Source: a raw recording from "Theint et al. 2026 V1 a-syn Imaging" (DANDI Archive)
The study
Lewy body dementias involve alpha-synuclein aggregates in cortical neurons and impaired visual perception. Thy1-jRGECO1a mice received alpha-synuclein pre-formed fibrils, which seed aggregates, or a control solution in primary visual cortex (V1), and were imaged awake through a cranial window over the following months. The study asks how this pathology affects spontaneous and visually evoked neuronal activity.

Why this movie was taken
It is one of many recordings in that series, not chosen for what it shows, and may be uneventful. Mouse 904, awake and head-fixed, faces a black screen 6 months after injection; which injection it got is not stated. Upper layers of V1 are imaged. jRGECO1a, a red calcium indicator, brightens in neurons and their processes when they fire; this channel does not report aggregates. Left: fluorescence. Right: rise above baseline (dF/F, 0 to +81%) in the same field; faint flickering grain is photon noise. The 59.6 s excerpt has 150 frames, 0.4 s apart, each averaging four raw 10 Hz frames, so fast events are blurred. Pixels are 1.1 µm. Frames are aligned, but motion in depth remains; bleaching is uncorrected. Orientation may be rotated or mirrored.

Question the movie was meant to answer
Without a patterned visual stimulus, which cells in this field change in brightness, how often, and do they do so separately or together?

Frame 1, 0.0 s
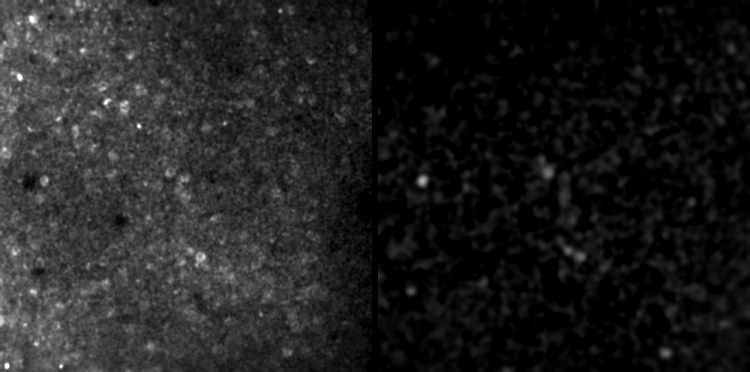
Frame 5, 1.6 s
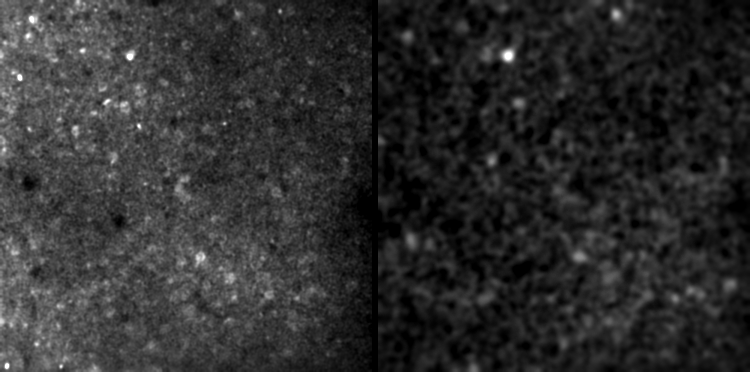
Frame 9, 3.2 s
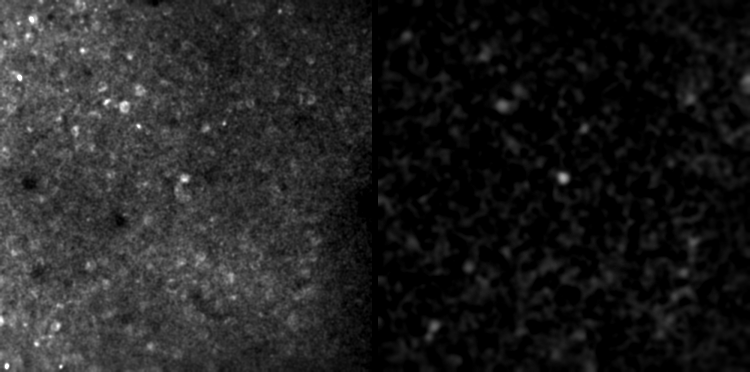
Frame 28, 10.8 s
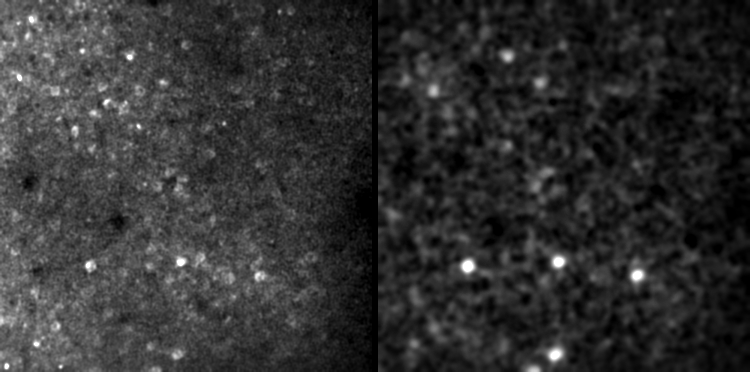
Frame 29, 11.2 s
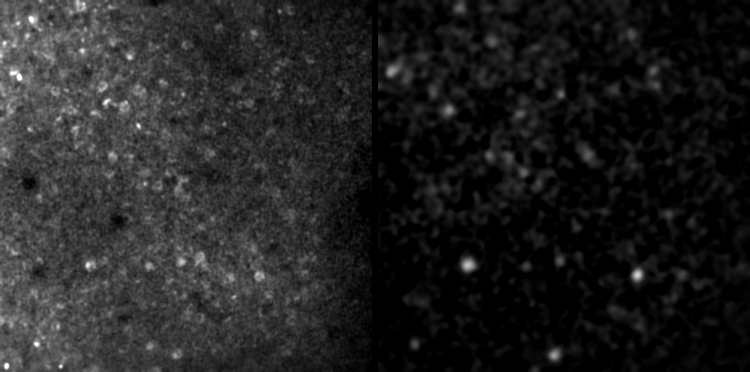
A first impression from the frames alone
Specks assumed calcium-insensitive also brighten during the broad rises. My earlier measurement gave speck changes of about 8-9% between the brightest and dimmest frames, against about 13% for the field. If the specks are lysosome-trapped indicator that cannot follow cytosolic calcium, much of the diffuse signal could be a shared brightness change. Sources could include small depth excursions, haemodynamic absorption, laser or detector drift, or aliased breathing and heartbeat. Out-of-focus neuropil above and below each speck could also produce it. This comes first because the wide rises, the pauses and the claim of shared input all depend on it. It cannot explain single bright somata against a dark field.

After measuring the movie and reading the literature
Bright specks mostly borrow the surrounding tissue's glow
Steady bright specks in a mouse visual-cortex calcium movie seem to brighten with the whole field, but on average their own light stays constant and the rise is light from surrounding tissue added on top, so a shared flicker or dimming of the whole image is not the main cause of the broad rises.

Tests first. Deciding whether specks share a brightness artefact needs a gain test, an offset test and a depth test. The gain test was run with controls. The offset test is partial. The decisive depth test, against a z-stack, cannot be run, and neither can a calcium-blind second fluorophore.

The observation stands: 34 of 34 steady, unclipped specks rise with the field here, and 83 of 83 in four other movies. Between dim and bright frames they gain 10.3% while the field gains 16.3%.

The reading that this is mainly a shared gain change is not supported. Laser power, detector gain or overlying absorption would scale the speck's own light with the field. After annulus subtraction its mean slope is -0.02 [-0.18, 0.16]; 30 of 34 specks fall below 0.5, although only 18 individually exclude 1. Extrapolating to a speck without background, which allows for displaced neuropil, gives -0.00 [-0.22, 0.21] over 310 specks in five movies from two mice. Artificial gain, injected forty times per movie, was recovered at 0.97-1.05. The simplest account is that fluctuating neuropil light is added to a constant speck, an option the first reader listed.

Several results limit this. Specks differ reproducibly from one another (reduced chi2 1.63), and a weak shared component exceeds chance though it ignores the field: small depth movement or activity in some specks remains possible, and modulation of 5% would have been missed. One movie's mean is negative, -0.27. Offset drift also predicts zero excess; dark patches and vessel lumens argue against it as the main cause but allow a share near 30% here. Mouse 465 has no usable specks.

Neural origin of the field change is inferred. Somatic transients are more frequent in the brightest quarter of frames, 210 against 68, and likewise in six of six movies, but sparse events at non-cell points also follow the field in three movies, so subtraction is imperfect. Removing the annulus lowers soma pair correlation from 0.253 to 0.006: raw wide correlation is mostly neuropil light.

Processing: four-frame averaging hides flicker faster than 0.4 s; 8-bit display clips the brightest specks; smoothing and resizing mix neighbouring light into specks, raising the additive share, but would preserve a slope of 1 under pure gain. A 60 s excerpt cannot address slow drift. None of these could turn a dominant gain into a zero slope, as injection into processed frames shows.

The nearest paper opened already describes non-responsive lysosomal jRGECO1a puncta; coherent neuropil and its leakage are also known. That these specks are lysosomes is untested. The source paper could not be opened.

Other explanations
1) Shared gain (laser, detector gain, absorption) as main cause: 3%. Predicts slope 1; found about 0. A share up to about 0.2 pooled, 0.39 in this movie alone, is not excluded.
2) Offset drift: 3%. It also predicts zero excess slope, so specks alone cannot reject it. Dark unclipped patches change in proportion to brightness (42 units: 43.5; 104 units: 95.7 per unit field) and lumens change by about 22-34 units against about 69 for rings (my product of mean and slope). An offset share up to about 30% is not excluded in this movie; a fit over all brightness levels had an intercept of 21 here, though negative in all others. Floor clipping (8% in two lumens) lowers lumen slopes.
3) Depth excursions: 10%. No shared speck component follows the field (r=-0.01; injected 10% modulation recovered r=0.93, 5% not); lateral shift r=-0.07. But the scatter among specks and a first component above chance (9.9% vs 7.5%) fit small depth movement or intrinsic activity. The decisive z-stack test cannot be run here.
4) Calcium response of some specks: 4% as main cause; without the steadiness filter the mean is 0.17 [0.00, 0.34].
Local haemodynamics: bounded on average by 1; vessel diameter not measured.

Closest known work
Nearest: PMC4846379 (Dana 2016, passages opened): jRGECO1a puncta co-localise with LAMP-1, are non-responsive, and puncta ROIs have 90% higher baseline and 20% lower dF/F than the soma. Same: constant bright puncta dilute a surrounding signal. Differs: within somata, no field-wide signal or gain test.
PMC6181368 (passages opened): Thy1-jRGECO1a lines accumulate indicator in lysosomes; neuropil corrected with r=0.7.
PMC5519560 (passages opened): V1 neuropil coherent over at least 200 um; leakage into vessel lumens, scale about 0.6. Other indicators; vessels, not specks.
PMC5823956 FISSA (passages opened): linear additive out-of-focus mixing. Method paper.
PMC12119086 (passages opened): haemodynamic occlusion of GFP in two-photon V1, a rival here.
PMC7318612 (abstract only): z-motion correction with a reference channel.
Left as new: only applying speck slope against background share as a gain bound in these recordings.

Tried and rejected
Wider cores: -0.03 and -0.11. An earlier, smaller speck set (14): -0.09 [-0.39, 0.29].
High-pass texture slope 0.66 in this movie: between gain and additive, but includes cell bodies whose own excess slope is 0.29, so not a speck test.
Skew of frame differences as a calcium signature: -0.40 to +0.82 across movies, inconsistent, unused.
Sharpness against field: negative in five movies, +0.75 in mouse 465; not independent.
Subtraction cuts soma pair correlation from 0.253 to 0.006, while event-count variance ratio stays 1.70 (null 95% 1.21). In mouse 123's other2 the ratio is 1.07, not above chance.
Not runnable: raw 10 Hz, z-stack, second fluorophore, vessel diameter.

